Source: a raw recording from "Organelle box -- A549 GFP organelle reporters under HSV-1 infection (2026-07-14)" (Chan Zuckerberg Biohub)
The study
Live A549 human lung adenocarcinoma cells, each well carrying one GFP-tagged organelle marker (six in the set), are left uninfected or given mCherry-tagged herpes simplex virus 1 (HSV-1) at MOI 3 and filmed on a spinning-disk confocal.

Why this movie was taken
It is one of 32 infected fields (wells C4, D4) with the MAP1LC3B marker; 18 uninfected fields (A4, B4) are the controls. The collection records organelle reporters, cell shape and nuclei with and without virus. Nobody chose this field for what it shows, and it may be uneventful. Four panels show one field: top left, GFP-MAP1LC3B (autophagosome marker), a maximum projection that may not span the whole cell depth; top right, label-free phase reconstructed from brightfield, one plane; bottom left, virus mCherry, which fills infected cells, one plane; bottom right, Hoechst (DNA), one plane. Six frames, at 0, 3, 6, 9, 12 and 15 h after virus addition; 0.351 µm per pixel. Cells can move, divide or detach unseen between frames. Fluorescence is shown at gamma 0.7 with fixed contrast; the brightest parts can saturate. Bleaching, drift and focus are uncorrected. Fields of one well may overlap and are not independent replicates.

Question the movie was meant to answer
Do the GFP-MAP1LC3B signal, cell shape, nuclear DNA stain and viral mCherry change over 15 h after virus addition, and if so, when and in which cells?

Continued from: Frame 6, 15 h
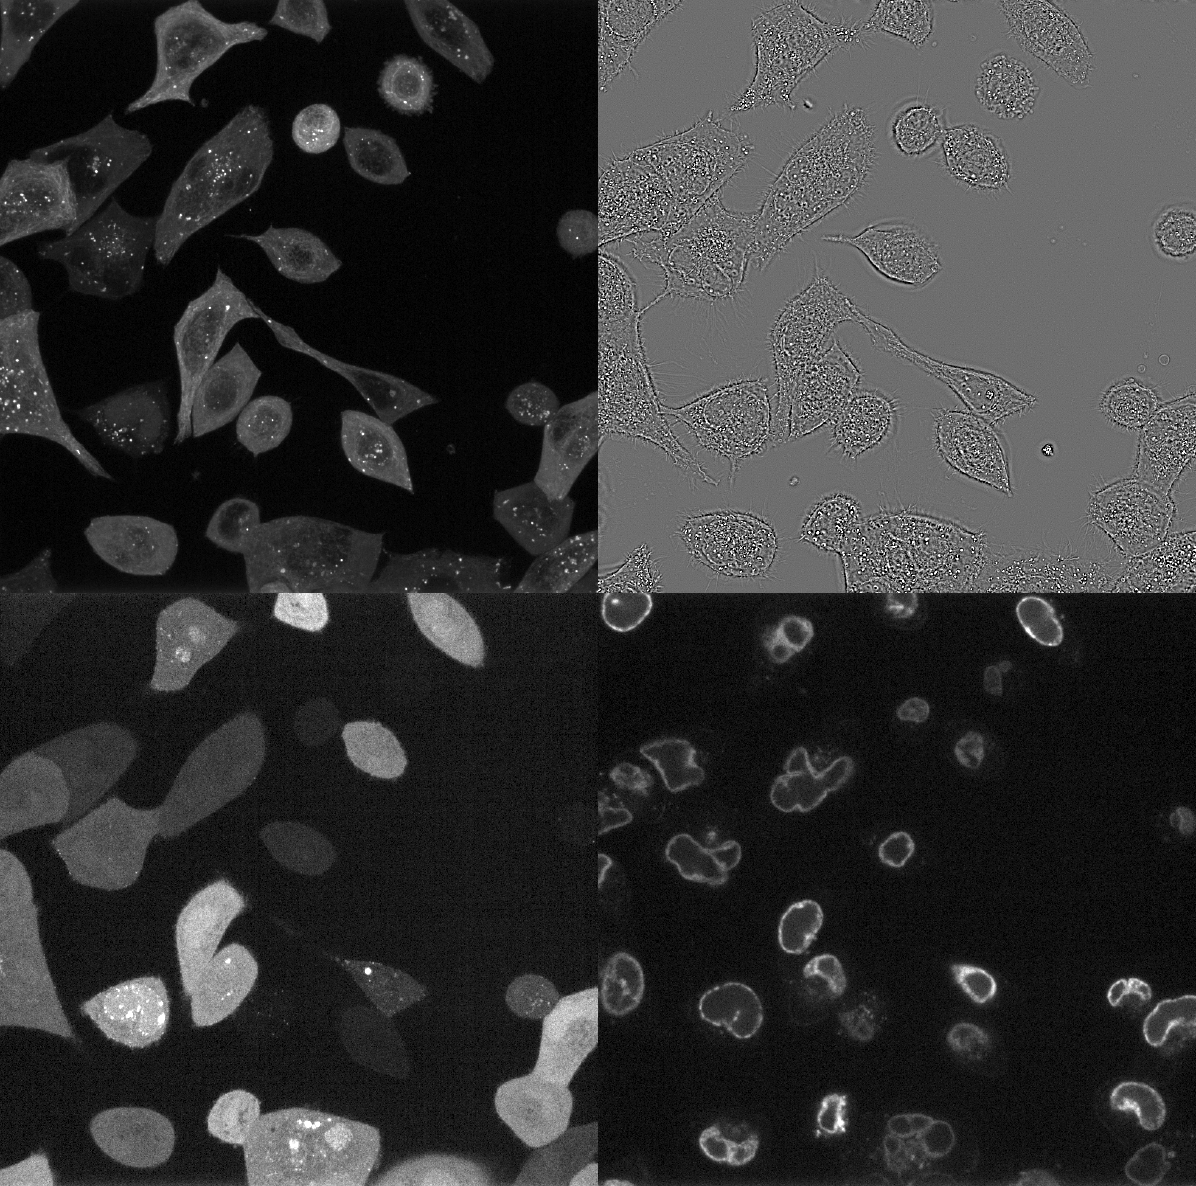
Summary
HSV-1 delivers its DNA to the nucleus, where viral replication can push host chromatin outward, while LC3B marks autophagosomes as puncta whose number reflects both formation and clearance. At 0 h no A549 cell showed mCherry, but LC3B puncta varied between cells and several nuclei were already lobed. Cells then contracted before the reporter appeared, from about 60% of the field at 0 h to 40% at 6 h and 35% at 9 h. At 6 h at least four cells expressed mCherry clearly and a few nuclei had chromatin at the rim. By 9 h about 18 of 29 cells were positive, many nuclei had hollowed, LC3B puncta had clustered in weakly positive or dark cells, and three cells at the lower edge had probably fused. About 25 cells were positive by 12 h. Signal in many kept rising to 15 h but stalled at a faint level in others. By 15 h the spindle cell had lost most bright puncta as its mCherry rose, while the left-edge cell gained them, and diffuse LC3B had fallen most in strongly positive cells. Positive cells remained attached, without clear lysis.

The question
Largely answered for mCherry, shape and DNA; partly for LC3B. Viral mCherry is absent at 0 and 3 h, present in a few cells at 6 h, about 60% at 9 h and nearly all by 12–15 h. Hoechst moves to the rim from 6 h and widely at 9–15 h. Cells contract from 3 h, often before detectable mCherry, and some later respread. In two uninfected fields cells instead spread and increased in number, with no mCherry and no comparable widespread hollowing of nuclei, while two other infected fields repeated the contraction and hollowing. Both changes therefore go with virus, although fields are few. LC3B puncta change in opposite directions between cells, with no field-wide course. Diffuse LC3B falls about 40% from 9 to 15 h in strongly positive cells, against about 10% in weak or uninfected ones. Clearance was not measured.

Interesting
1. In the round cell chromatin was clearly at the rim while mCherry was barely detectable at 9 h, and the dark spindle cell's nucleus had begun to clear; both became clearly positive later. Replication may start before detectable reporter. Low to moderate confidence, since the round cell already had a rimmed nucleus at 0 h. Test: image a replication-compartment marker such as ICP8 in z-stacks, with and without a viral polymerase inhibitor.

2. Infections do not all progress. The blebbed cell near the upper edge and a small round cell beside the spindle cell stayed contracted and essentially dark without clear chromatin rims, and several faint cells stopped rising after 9 h. In other work most HSV-1-infected cells yield few or no progeny [PMC6570482]. Stress may contribute, but one round cell was strongly positive and one faint cell respread. The difference is clear, its cause is low confidence. Test: relate early shape to viral genome and ICP4 staining across many fields, with a viability dye.

3. mCherry gathers inside nuclei, as bright bodies at the margin of the polygonal cell's nucleus and within nuclei of the two-nuclear-body cell and the multinucleate lower-edge cell. Viral assemblies or aggregates are likelier than lysosomes; tagged capsid protein can aggregate in nuclei [PMC3432071], but which protein carries mCherry here is not stated. The position is clear, its cause uncertain. Test: z-stacks with lamin and capsid staining, photobleaching, and a membrane dye with short intervals to confirm fusion.

